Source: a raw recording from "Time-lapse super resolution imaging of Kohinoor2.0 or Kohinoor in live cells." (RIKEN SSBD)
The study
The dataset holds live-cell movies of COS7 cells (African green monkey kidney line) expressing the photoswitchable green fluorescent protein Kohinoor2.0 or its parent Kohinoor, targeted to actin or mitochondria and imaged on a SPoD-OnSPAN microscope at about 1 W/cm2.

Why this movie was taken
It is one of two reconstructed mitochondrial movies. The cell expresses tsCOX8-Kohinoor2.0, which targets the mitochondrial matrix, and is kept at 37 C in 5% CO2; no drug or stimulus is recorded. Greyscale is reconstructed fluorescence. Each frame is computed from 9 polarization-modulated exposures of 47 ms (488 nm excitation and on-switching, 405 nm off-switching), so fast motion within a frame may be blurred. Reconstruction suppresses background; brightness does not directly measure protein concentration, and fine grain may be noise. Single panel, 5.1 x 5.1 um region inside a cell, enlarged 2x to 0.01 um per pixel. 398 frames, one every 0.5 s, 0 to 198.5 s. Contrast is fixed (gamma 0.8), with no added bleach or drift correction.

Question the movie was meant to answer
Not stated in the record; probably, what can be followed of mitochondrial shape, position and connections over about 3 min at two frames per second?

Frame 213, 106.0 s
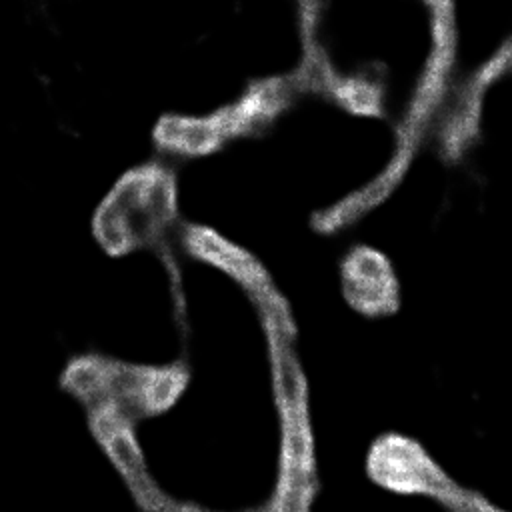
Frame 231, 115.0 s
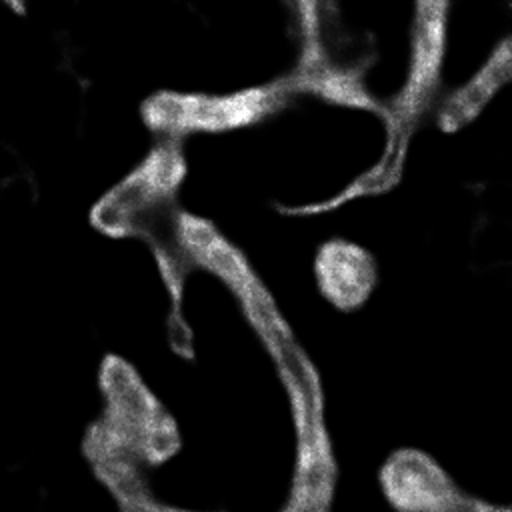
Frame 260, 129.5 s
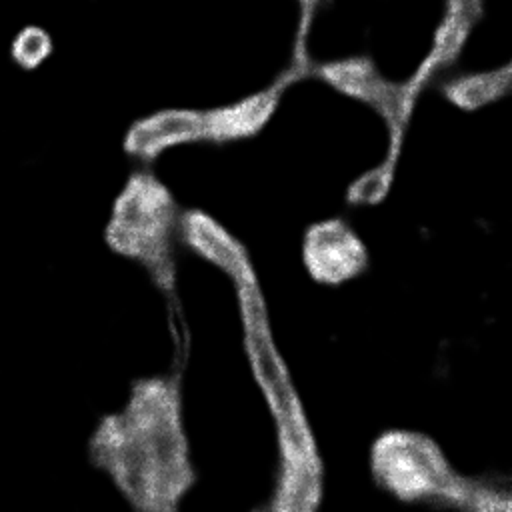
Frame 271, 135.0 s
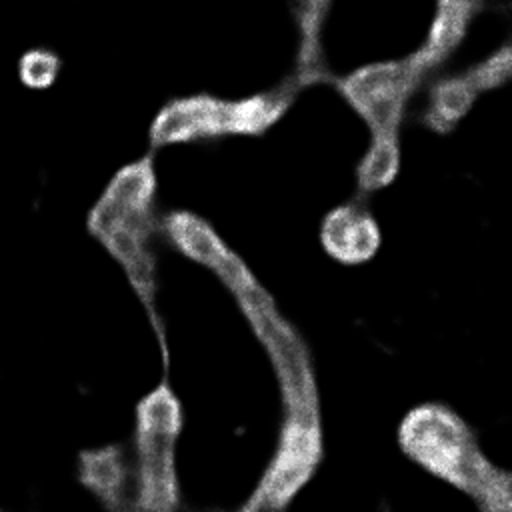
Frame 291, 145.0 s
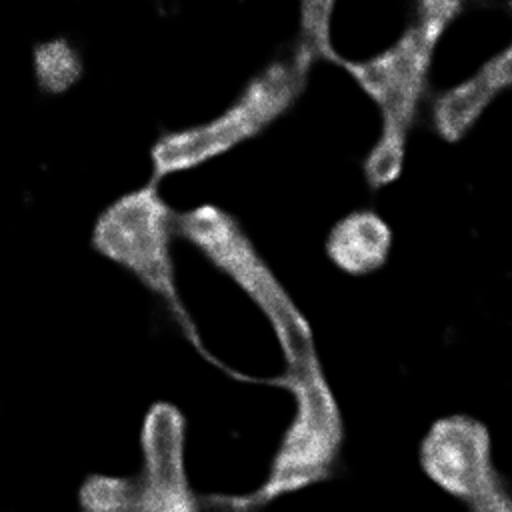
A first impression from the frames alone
One tether keeps landing at the same two places even when the organelle waiting there has changed. Seen: the tail reaches the near end of the lower-left rod at about 106 s. After being lost, it reaches the U's short arm at 127-135 s, in nearly the same position in the patch (within roughly 0.2 um by eye). It then moves to the long tubule's flank by 138.5 s, releases by 150 s and is back near the same site by 154.5 s. Inference: because the first site is reused with a different partner, the place or track (a microtubule, ER contact or other scaffold) may set where the thread docks, rather than recognition between two mitochondria. Known: motors draw thin mitochondrial tubules along microtubules. The return to the long tubule was in the notes; the reuse of the first site was not.

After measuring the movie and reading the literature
Mitochondrial thread probably re-touches the same rod
In one movie, a thin thread from one mitochondrion twice touches neighbours in roughly the same area, but the supposedly new neighbour at the first place is probably the original rod after a temporary merger, so the movie does not show a place being reused with a different partner.

What cannot be tested comes first: microtubules and ER are unlabelled, no drug was used, there is no drift marker, and a matrix label cannot tell fusion from overlap. Everything below is one thread in one cell, with two contacts at a first place and two docks on a long tubule.

The reader saw a fine tail touch a rod, lose it, touch a U's short arm at nearly the same spot, then dock, release and re-dock on the tubule, and inferred that place rather than partner sets docking. The cycle is real. The change of partner is not shown. The rod merges with or overlies the lower tubule from about 95 s, and at 150.5 s the short arm is a free rod of matching length, 140 against 135-143 px. Template tracks put the arm inside the earlier rod and the other arm on the lower tubule. Against this, the emerged rod is about 8-30% larger in later frames and brighter in total, and the tracks drift by up to about 0.2 um and do not agree on which end is met. Same rod is probable, about 0.75, not proven.

The place is looser than stated. Renewed contact starts 0.49 um away, reaches 0.8 um and settles 0.29-0.33 um away. With no partner the tip rests there about 8 s within a few hundredths of a micrometre. Only 10% of the reachable patch outline is as close as that final join, which favours some guidance; but on the tubule 27-31% of the reachable flank would count as a return, so that re-docking is unremarkable.

A spur in line with the thread later projects beyond the tubule, and the contact moves about 0.5 um while its distance to the tubule's end falls by 1.2 um. Crossing along a track is possible; shortening of the tubule is too.

Projection matters: the image is a single plane view, so overlap in depth can pass for landing or merger. Each frame combines 9 exposures, so doubled or forked tips are probably motion, and weak strands may be suppressed. These could produce false contacts or false releases, but not a thread lasting many frames. The 5.1 um crop hides the parts of the tubules below the frame edge.

The other mitochondrial movie shows no partner substitution (0 of 1), only a hook reclosing on the same neighbour. The source passages read mention fusion and fission, not threads. The nearest opened paper, PMC9725753, states that fission and fusion cycles recur at ER-set places; thin tubules pulled along microtubules are known in this cell type. Nothing general is left as new.

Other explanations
1) Geometry alone: a limited tail on a slowly moving body, with few neighbours. For: the tip rests there without a partner; flank return has a chance share of 27-31%. Against: only 10% of the reachable patch outline is as close to the first contact as the final join; the curved run from arm to flank looks guided. About 0.4 as a sufficient account; overlaps the best explanation.
2) A fixed track or ER node sets the place (the reader's idea). For: tip pause without a partner; the 10% share; a spur in line beyond the tubule; contact nearly still while its distance to the tubule's end falls. Against: first touch 0.49 um and overlap 0.8 um away; partner change not shown; tubule shortening not excluded; nothing labelled. About 0.35 as a contribution.
3) Partner-borne site on the rod. For: first recontact is near the tracked lower-right rod end, (181,431) at frame 253, against a touch at (195,410). Against: the join finishes on the arm's top. About 0.15.
4) The short arm really is a different organelle, as the reader held, or a new piece cut from both. For: larger area and brighter sum afterwards; a matrix label allows mixing. Against: length match and tracks. About 0.25.
5) A strand below detection never left after 150 s. For: matrix label, background suppressed. Against: the blunt free end swings about 0.3 um away. About 0.15.
6) Reconstruction or motion artefact for the thread as a whole: below 0.03, as it persists over many frames. The doubled thread (frame 260) and forked tip (frame 300) are probably motion within the 9 exposures.

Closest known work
Nearest: PMC9725753 (opened). Its introduction states that fission and fusion cycles occur at the same location, hot spots dictated by the ER (citing Abrisch 2020), and it counts 63 of 85 control fusions (74%) as tip-to-middle. Same: recurrent, place-linked tip-to-flank contact. Differs: labelled ER and fusion proteins there; one unlabelled thread here.
PMC7478960 (opened): KIF5B-driven thin tubules in COS-7 extend, retract and fuse, often at ER contacts. Same structure; reuse of landing places not seen in the passages read.
PMC10215794 (opened): review; protrusions follow microtubules, and networks form by repeated pulling and fusion.
PMC10998583 (opened): COS-7 tails extend, retract or are cut; few after nocodazole. Concerns fission, not docking.
PMC3359327 (opened): paired fusion and fission events; no thread or place analysis seen.
PMC8350982 (opened): source paper.
Left as new: nothing general; only a description of one thread whose tip rests at one spot between contacts.

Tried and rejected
Skeleton-end tip detection failed where the tip met another organelle, so contacts are by-eye readings. Thresholding could not separate the merged patch. Template tracking through the merger has high frame-to-frame correlation (0.84 or more) but drifts: the control misses closure by about 17 px, and forward and backward tracks do not end on the same rod end. My earlier statement that the contact moved to the opposite end is therefore withdrawn to undecided. The chance shares assume uniform landing on the outline within a chosen reach (1.55 um from (175,290) for the patch, 2.0 um from (180,300) for the flank), ignore the tail's memory of position and rest on two recontacts, so no p value is claimed. A second thread below the rod at 96.5-104.5 s persists while the tail is retracted, so it was not taken as the same tail. Fig4b was checked by eye only.

